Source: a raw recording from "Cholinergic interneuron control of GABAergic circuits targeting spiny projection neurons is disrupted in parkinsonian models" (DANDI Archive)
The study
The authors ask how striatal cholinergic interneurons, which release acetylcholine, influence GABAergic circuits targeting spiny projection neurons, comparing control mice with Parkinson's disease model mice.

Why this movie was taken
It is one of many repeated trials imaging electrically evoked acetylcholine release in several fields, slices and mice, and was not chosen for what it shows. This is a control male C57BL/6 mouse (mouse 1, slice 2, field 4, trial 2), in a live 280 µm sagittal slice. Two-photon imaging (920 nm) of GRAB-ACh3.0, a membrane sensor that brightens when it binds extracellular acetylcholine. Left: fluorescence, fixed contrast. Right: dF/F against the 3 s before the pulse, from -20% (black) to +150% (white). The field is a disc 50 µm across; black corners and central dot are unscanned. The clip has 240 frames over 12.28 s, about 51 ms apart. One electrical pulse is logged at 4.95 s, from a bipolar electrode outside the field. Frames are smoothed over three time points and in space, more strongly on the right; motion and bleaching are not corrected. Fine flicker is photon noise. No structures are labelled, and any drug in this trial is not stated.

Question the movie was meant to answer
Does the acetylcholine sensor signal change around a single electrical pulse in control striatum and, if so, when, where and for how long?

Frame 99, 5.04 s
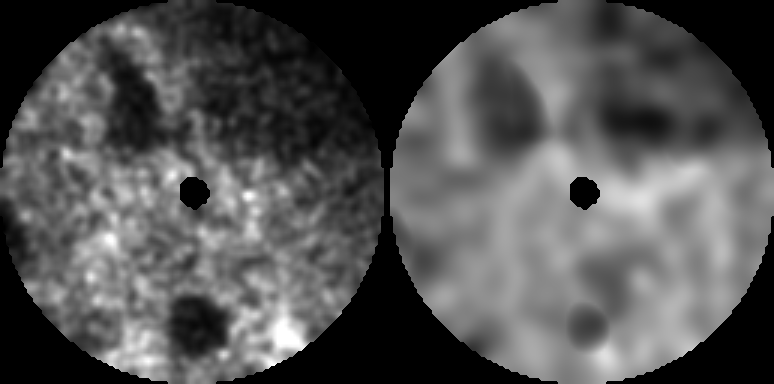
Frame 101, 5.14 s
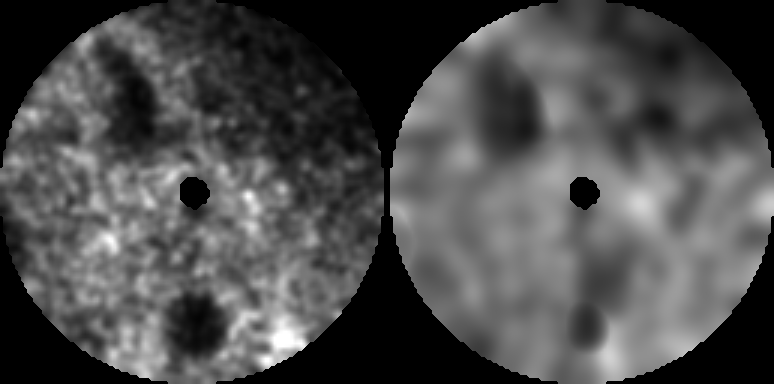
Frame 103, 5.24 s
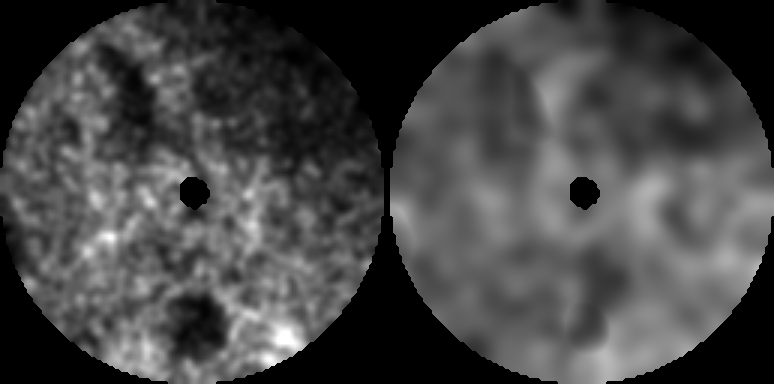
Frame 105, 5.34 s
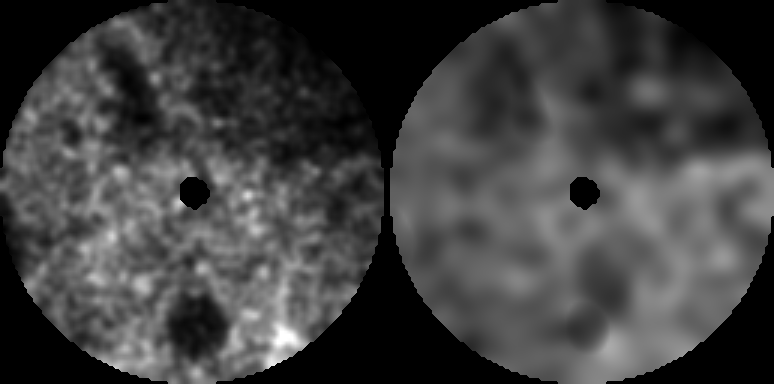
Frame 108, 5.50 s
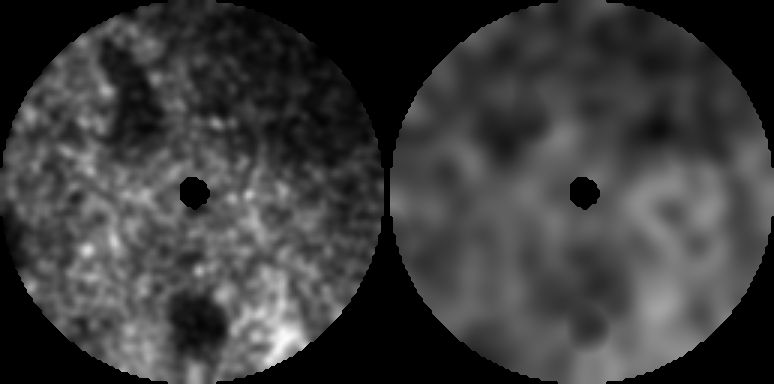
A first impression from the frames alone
The whole acetylcholine sensor response decays unusually slowly after one pulse. Seen: typical neuropil dF/F falls from about 75% near 5.04 s to 40-45% at 5.34 s, about 37% at 5.50 s, 15% at 6.06 s and 3-5% at 6.73 s. Half is lost in about 0.5 s. The notes record 0.15-0.26 s in four other mice of the study, and a field in another slice of this mouse that was also slow to finish. Known: faster decay of the same sensor elsewhere means its off-rate alone need not set this pace, and blocking acetylcholinesterase prolongs the signal. Inference: acetylcholine lingers through slow clearance or an unstated drug, or axons keep releasing asynchronously. If the slowness follows the mouse, clearance or axon excitability may vary between control animals enough to matter when comparing with Parkinson's model mice.

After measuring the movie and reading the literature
One mouse's acetylcholine signal lingers, cause unknown
In 2 of 2 recordings from one control mouse, but in none of 4 from other mice, the acetylcholine signal after a shock listed as a single pulse took about one to two seconds to fade; release that went on, slow removal, an unlisted pulse train or a drug could each explain it.

What could not be tested comes first: the stimulus waveform, the drug table, cholinergic spiking and other trials of this field were unavailable, so the cause below is inference.

A shock to striatum makes cholinergic axons release acetylcholine together, and the sensor signal falls as transmitter is broken down and diffuses. In this control mouse it falls slowly: half the peak remains at 0.50 s and a tenth at 1.43 s, with tau 0.75 s. In 4 of 4 movies from other mice half is lost within 0.15-0.23 s and tau is 0.19-0.28 s. The slowness spans the field. Drift, clipping, bleaching, shared smoothing and peak size do not explain it. The one other-slice movie from this mouse also finishes slowly, but differently: it loses half in 0.27 s, near the other mice, then holds a tail above 20% for about 1 s. Slow finishing is therefore seen in 2 of 2 movies of this mouse, but animal, recording day and protocol cannot be separated.

First-order removal gives a decay that is a sum of exponentials. Both movies of this mouse depart from that more than baseline noise allows, and none of the four others does by the same hump test, although an overall misfit test also flags C m3 and, marginally, PD m1. The departure is clear in the sibling, whose loss rate goes 2.3, 0.8, 2.5 per second. It is small in the main movie, where that rate test is negative. A weak release lasting 0.9 s (main) or 1.1 s (sibling) beats a single exponential, but in the sibling a biexponential does slightly better. The one spontaneous event in the sibling halves in 0.2-0.31 s, depending on region, against 0.10 s for one in PD m1, which leans toward slow removal. I put continued release at about 50% and slow removal alone at about 35%.

Continued release need not be natural. The metadata link this file to a study using the same slices and solution, in which fields received one pulse or a 20-pulse, 20 Hz train of about 0.95 s, and later quinpirole and sulpiride. The fitted durations sit near that train, although the record says a single pulse. That study also says control signals return to baseline within 1 to 2 s, so this mouse is unusual only against the four others opened.

The source paper reports return to baseline within a few seconds and similar kinetics between groups; no mouse-level decay was found in the passages read. Longer signals after acetylcholinesterase block are known. What is left as new is a two-phase decay in one slice and one slow mouse against four. Reading the stimulus and drug record for these files is the decisive next step.

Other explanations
1. Slow removal alone (weak acetylcholinesterase, cooler or poorly perfused slice, inhibitor), about 35%. For: main is near mono-exponential, tau 0.68 s; the one spontaneous event in the sibling (0.2-0.31 s) outlasts the one in PD m1 (0.10 s); AChE inhibition lengthens GRAB-ACh3.0 signals with no significant single-pulse peak change. Against: the sibling's shelf and re-acceleration; no inhibitor appears in the imaging Methods read. Not testable here: no inhibitor or temperature data.
The next three are alternative causes inside the 50% for continued release.
2. Unlabelled train, about 20%. The paper cited in the file's metadata used the same 280 um sagittal slices and ACSF with one pulse or 20 pulses at 20 Hz, nominally 0.95 s; fitted stops are 0.9 and 1.1 s. Against: the record and the source Methods say a single pulse, and 51 ms frames cannot resolve 20 Hz.
3. Unstated D2 drug, about 12%. Sulpiride raised evoked signal area in controls in that protocol. Against: session id carries CTRL and none (meaning inferred). Drug table unavailable.
4. Genuine after-discharge or asynchronous release, about 18%. For: release-like shape. Against: no spiking data; a spontaneous event also occurs in fast PD m1 (9.5 SD) and none is clear in the slow main movie.
5. Sensor saturation or kinetics, motion, bleaching, display, about 5%. Against: fast decay at equal or higher peaks, negligible drift and clipping.
The remaining 10% is left unassigned, including mixtures.

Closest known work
Nearest: PMC12674127 (opened in parts), whose preprint DOI is in this file's metadata. Same: GRAB-ACh3.0, two-photon, 50 um disc, 280 um sagittal slices, matching ACSF. It states that control signals decay to baseline within 1 to 2 s, so this mouse lies within or near that published range and is unusual only beside the 4 other movies opened. Differs: reports area, with no decay shape or mouse-to-mouse variation in the passages read. Left as new: only the two-phase decay in 1 slice and the contrast of 1 mouse with 4 others.
PMC13449880 (opened in parts): an AChE inhibitor tripled the GRAB-ACh3.0 signal area and lengthened half-life with no significant single-pulse peak change. Same direction; a drug was added.
PMC10611775 (opened, passages): acetylcholine waves of about half a second in vivo, spontaneous dopamine events in slices. Related; no decay test after one pulse.
PMC8878708 (opened, passages): model in which diffusion ends local signals and wider clearance takes hundreds of ms. A reason not to equate a local event with a field-wide one.

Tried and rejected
First nonlinear release fits converged badly and were replaced by a grid fit. A check was run on only two of the four other mice: added release also improved C m3 (208 to 79, biexponential 75) and PD m1 (84 to 45-48, biexponential 76), but mostly as a decaying component with negligible constant release at late stops, so better fit alone is not specific to this mouse. Deconvolution with assumed 0.15-0.30 s kernels put 43-61% of release after 5.15 s in main and 34-53% in the sibling, against 0-30% elsewhere; it presupposes fast clearance and is not used as proof. The argument that a fast spontaneous event proves normal clearance was dropped after a check: the half-time depends on the region and is longer than in PD m1. The goodness-of-fit sum in a check also rejected pure exponentials in C m3 (P<0.01) and marginally in PD m1 (0.048), although the hump statistic did not (0.14, 0.35). A shelf was not established in main. Searches for prolonged or asynchronous striatal release after one pulse showed no direct precedent in titles and abstracts.

